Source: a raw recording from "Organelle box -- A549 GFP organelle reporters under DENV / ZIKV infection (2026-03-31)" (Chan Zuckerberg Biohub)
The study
Live A549 human lung adenocarcinoma cells, each well carrying one GFP-tagged organelle marker, were imaged in 3D by spinning-disk confocal in two uninfected wells, a Dengue virus well and a Zika virus well.

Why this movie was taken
It is one of nine fields from the Zika well (D1) with this marker, in a collection made to follow organelles over time; it was not chosen for what it shows. Left: GFP-SEC61B, marking endoplasmic reticulum, as a maximum projection that may not span the cells' whole depth, shown at gamma 0.7 with fixed contrast; the brightest parts can saturate. Right: label-free phase of the same field, one plane. Scale 0.352 µm per pixel. There are only four frames, at 0, 6, 12 and 18 h after the first; filming began a few hours after virus was added, at an unstated dose. No channel reports which cells are infected. Cells can move, divide or detach unseen between frames. Bleaching, drift and focus are uncorrected. Fields of one well may overlap and are not independent replicates.

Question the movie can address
Do SEC61B signal, cell shape or cell number change over 18 h in the Zika virus well, and how does this compare with the uninfected and Dengue wells?

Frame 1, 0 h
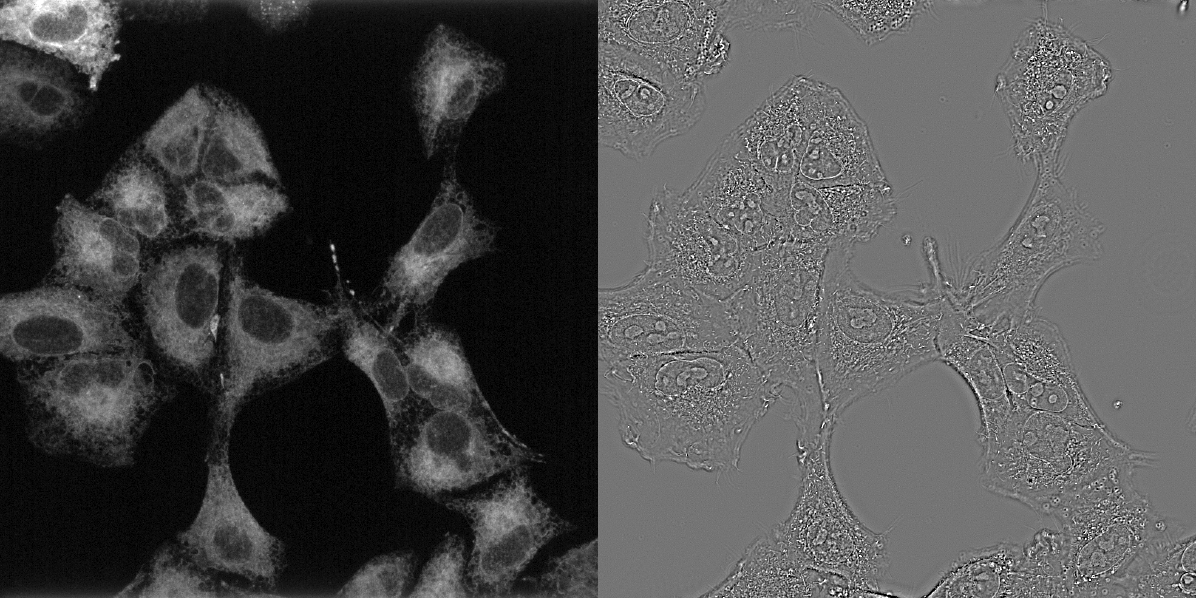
These A549 lung epithelial cells carry GFP on SEC61B, a tail-anchored subunit of the Sec61 channel through which new secretory and membrane proteins enter the endoplasmic reticulum, so the marker outlines a membrane system that runs from the nuclear envelope to peripheral tubules. Zika virus depends on this organelle: in other work, its polyprotein is made and inserted at ER membranes, and its RNA is copied in small ER invaginations, often with ER gathering beside the nucleus. The experiment asks whether ER, cell shape and cell number change as infection could advance.

At this first time point the cells are adherent and well spread, in a loose, subconfluent sheet joined by long, stretched extensions, with nucleoli visible in phase and no widespread rounding. SEC61B rims the nuclei, is dense around them and thins into a lacy network at the edges. Several cells have a denser patch beside the nucleus; greater cell thickness or ordinary sheet-rich ER could explain this as readily as early viral remodelling. Some nuclei are lobed or lie in close pairs, and one much brighter cell at the field's corner probably expresses more marker. Bright beads along a thin process may be ER-containing swellings in a retracting tail. None of these features identifies an infected cell.

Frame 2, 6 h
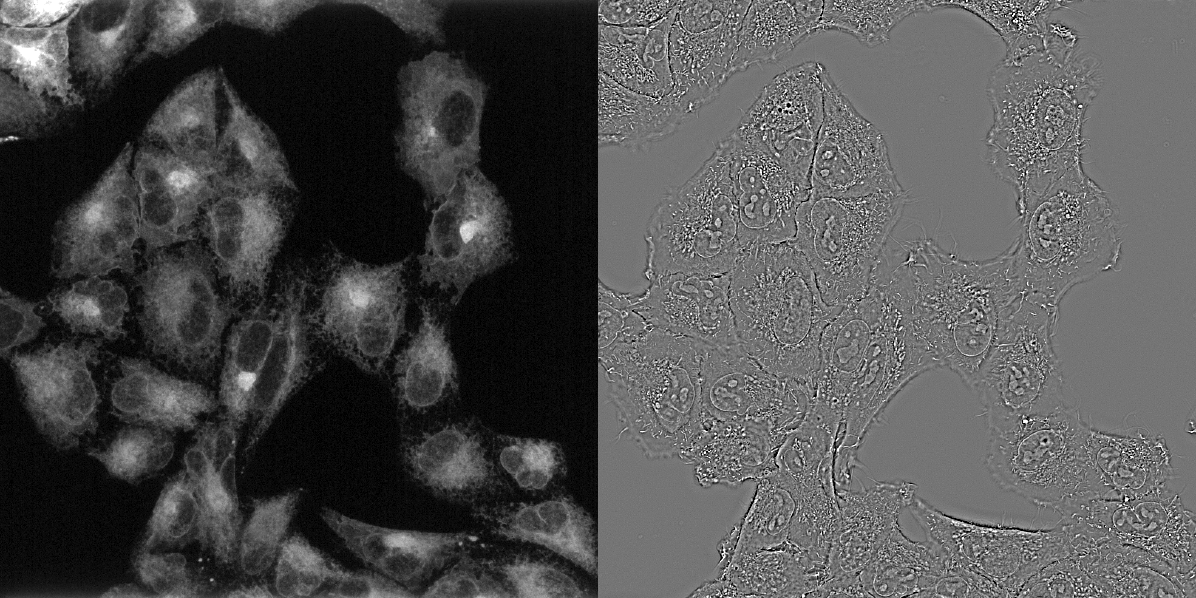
The ER has become reorganised in a subset of cells: SEC61B is now concentrated in compact, sharply bounded masses against the nucleus, well beyond the diffuse perinuclear density seen at 0 h. At least four cells carry a conspicuous one, typically about 6 µm across, and a few more hold a smaller or softer one, while other neighbours have only broad brightening or ordinary reticular ER. Around the masses the nuclear rim and lacy peripheral tubules persist, so membrane has gathered locally without the whole network collapsing. In other work, Zika concentrates ER into perinuclear replication compartments containing viral proteins (PMC10754076), and the cell-to-cell variation here would fit asynchronous infection. Overexpressed ER membrane proteins can also stack ER, but cells with the same marker in two uninfected fields show no comparable masses at this time, only diffuse density and rare small spots. A viral cause is therefore probable, though nothing here shows which cells are infected.

The cells remain spread, with nucleoli visible and no widespread rounding. More cells occupy the field, through division, immigration or both, and the sheet has rearranged. The beaded process is gone, compatible with retraction.

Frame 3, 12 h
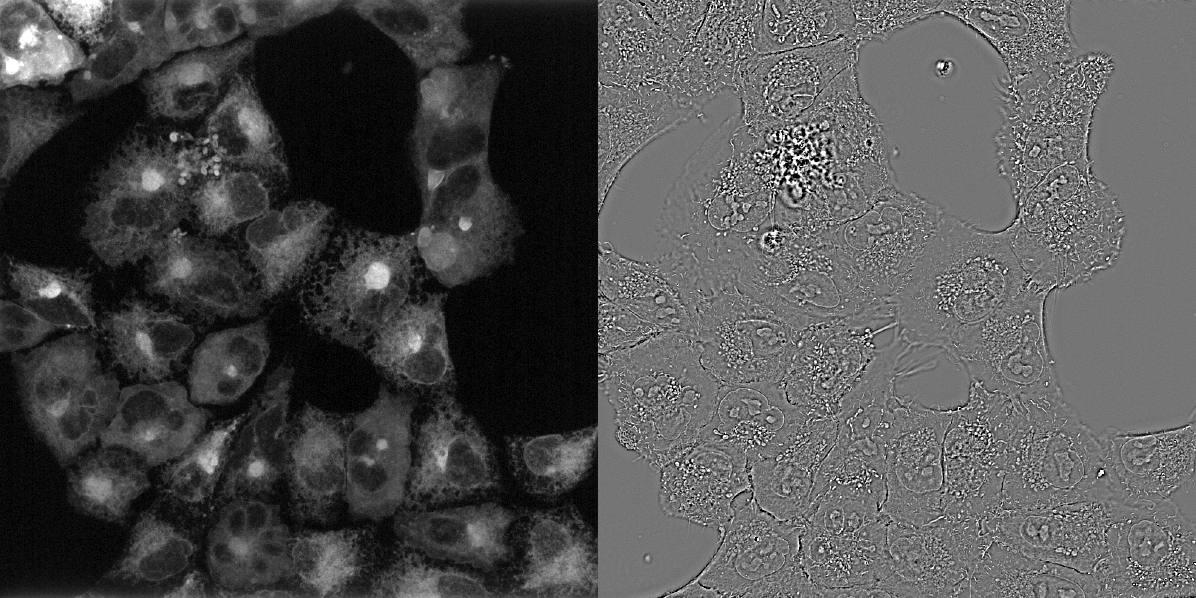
More cells now gather ER beside the nucleus, and some change the whole network. Compact SEC61B masses appear in about half of the cells, often rounder than at 6 h. One cell that probably already had an angular core within diffuse perinuclear ER now holds a smooth, round, brighter mass about 9 µm across, surrounded by ER with coarse, dark gaps, so its membrane has condensed further. Those gaps could be vacuoles or a thinned network. This spread is what advancing Zika replication would probably produce, but the marker cannot show virus.

In several other cells the lacy ER has given way to smooth signal reaching the cell edge, with faint nuclear rims and small masses remaining. Their dark nuclei argue against freely diffusing GFP; finely fragmented or densely packed ER is possible, though cell thickness or focus could blur tubules. Two such cells also contain smooth, SEC61B-filled bodies with a brighter rim, up to about 10 µm across, which suggests membrane being partitioned into closed domains such as whorls or blebs.

One cell has probably died: SEC61B-positive beads coincide with a refractile cluster in phase, resembling apoptotic fragments. Most cells nevertheless remain spread, and the sheet has become more crowded, so widespread death has not begun.

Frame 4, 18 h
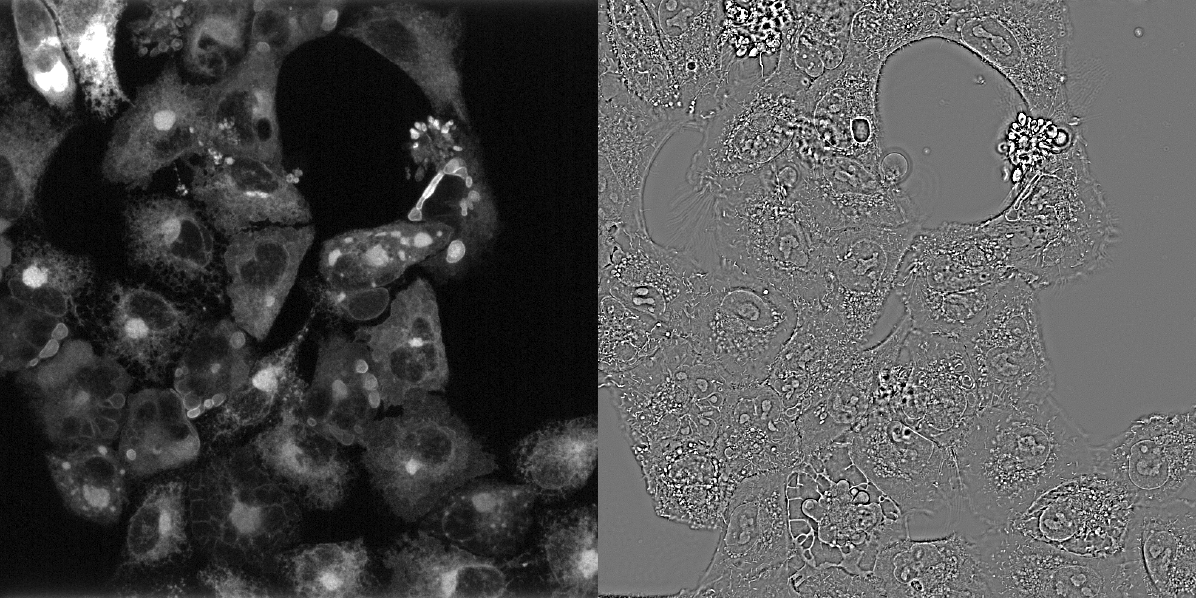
The cells now show advanced ER remodelling, and death has become more frequent. Compact juxtanuclear SEC61B masses are present in most cells, so at the level of the sheet the change lasts; a few cells now contain several separate bright bodies. The smooth ER pattern is also common, yet other cells keep lacy tubules, so the response remains uneven.

One cell has become strongly vacuolated: phase shows large compartments, and SEC61B runs as thin strands between them around a central mass. In other work, Zika causes ER-derived vacuolation and paraptosis-like death (PMC6971992), which may fit here, though this marker does not prove the vacuoles' origin. Rim-bright, ER-containing bodies, seen in two cells at 12 h, now lie in or against several more, one of them a rod beside a nucleus; they could be ER whorls, blebs or engulfed debris.

Two further refractile clusters with SEC61B-positive beads suggest new deaths, while the earlier cluster has largely dispersed, leaving scattered beads. Most cells remain spread, and the sheet has stopped expanding: the cell-covered area is unchanged since 12 h, and cell number does not clearly rise. Two uninfected fields keep lacy ER, show no such masses or fragments and go on filling space, which supports a viral cause. Two Dengue fields develop similar masses, so the ER gathering is not specific to Zika.

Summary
SEC61B marks the ER, where membrane and secretory proteins enter the secretory pathway and where, in other work, Zika makes its polyprotein and copies its RNA. At 0 h the A549 cells were spread, with ER running from the nuclear rim into lacy peripheral tubules and only diffuse perinuclear density. By 6 h at least four cells had gathered ER into conspicuous juxtanuclear masses about 6 µm across while keeping peripheral tubules. By 12 h about half carried masses. Some cells had also exchanged the lacy pattern for smooth signal, two held rim-bright ER bodies, and one cell had probably fragmented. At 18 h masses were present in most cells, one cell was strongly vacuolated, rim-bright bodies were more numerous, and two more refractile, SEC61B-positive clusters suggested further deaths. Most cells stayed attached and spread. This uneven progression fits asynchronous infection and the perinuclear replication compartments described for Zika and Dengue (PMC10754076). Uninfected cells with the same marker did not develop it, so marker expression or culture alone is an unlikely cause, but infection was not measured.

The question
SEC61B distribution clearly changes, and the compared fields point to virus. Compact bodies rose from 1 to 9, 21 and 28 at the four times here, the last including scattered and rim-bright bodies, and a second Zika field behaved alike. Two uninfected fields stayed near background, with only small, irregular bright patches. Two Dengue fields reached a similar density by 12 h with larger masses, but had fewer or smaller ones at 6 h, so the masses are shared by both viruses and perhaps begin earlier in the Zika well. Total signal did not rise or fall uniformly, but the median signal within cells fell by about a quarter in both Zika fields, under a tenth in both uninfected fields and by 4 and 20% in the Dengue fields, consistent with ER leaving the network or the network thinning. Most cells keep their spread shape; vacuolation and fragmentation affect a minority, at 12 and 18 h. Similar fragmented clusters and at least one vacuolated cell appear at 18 h in the Dengue fields, and no fragmented clusters in the uninfected ones. Cell number rises mainly between 0 and 6 h, from about 24 to the mid-thirties, then shows no clear further rise. Cell-covered area stops growing after 12 h in both Zika fields while it still grows in the uninfected and Dengue fields, so slowed growth, loss or both may accompany infection. One well per virus, a few fields and unknown doses limit this, and projection, saturation and expression differences make the numbers approximate.

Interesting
First, the smooth ER pattern often coexists with a compact mass, so peripheral ER may be reorganised as membrane gathers centrally. I am confident of the pattern, not its cause. Viral NS3 or dsRNA staining, electron microscopy and photobleaching would separate viral membranes, marker-induced stacks and fragmented ER.

Second, a cell at 12 h holds several rounded, SEC61B-poor compartments around a central mass, close to where the vacuolated cell lies at 18 h. At least three contain nucleoli in phase, so these are mainly nuclear lobes or several nuclei, not early vacuoles. Lobed nuclei also occur at 0 h and in uninfected cells, so lobing alone is no sign of infection; whether a growing ER mass deepens it is open. The vacuolated cell therefore has no clear precursor here. Frequent imaging with nuclear, ER-lumen and endolysosomal markers would show how vacuoles arise, and caspase inhibition would help test whether vacuolation and fragmentation are separate death routes.

Third, rim-bright bodies are already present at 12 h in cells roughly 90 µm from the main cluster of fragments in view, and they increase by 18 h. That makes ER whorls or blebs formed within the cell more likely than engulfed debris, though neighbours could still take up fragments later; confidence is moderate. Electron microscopy, or mixing labelled and unlabelled cells with plasma-membrane and lysosomal markers, would test this.

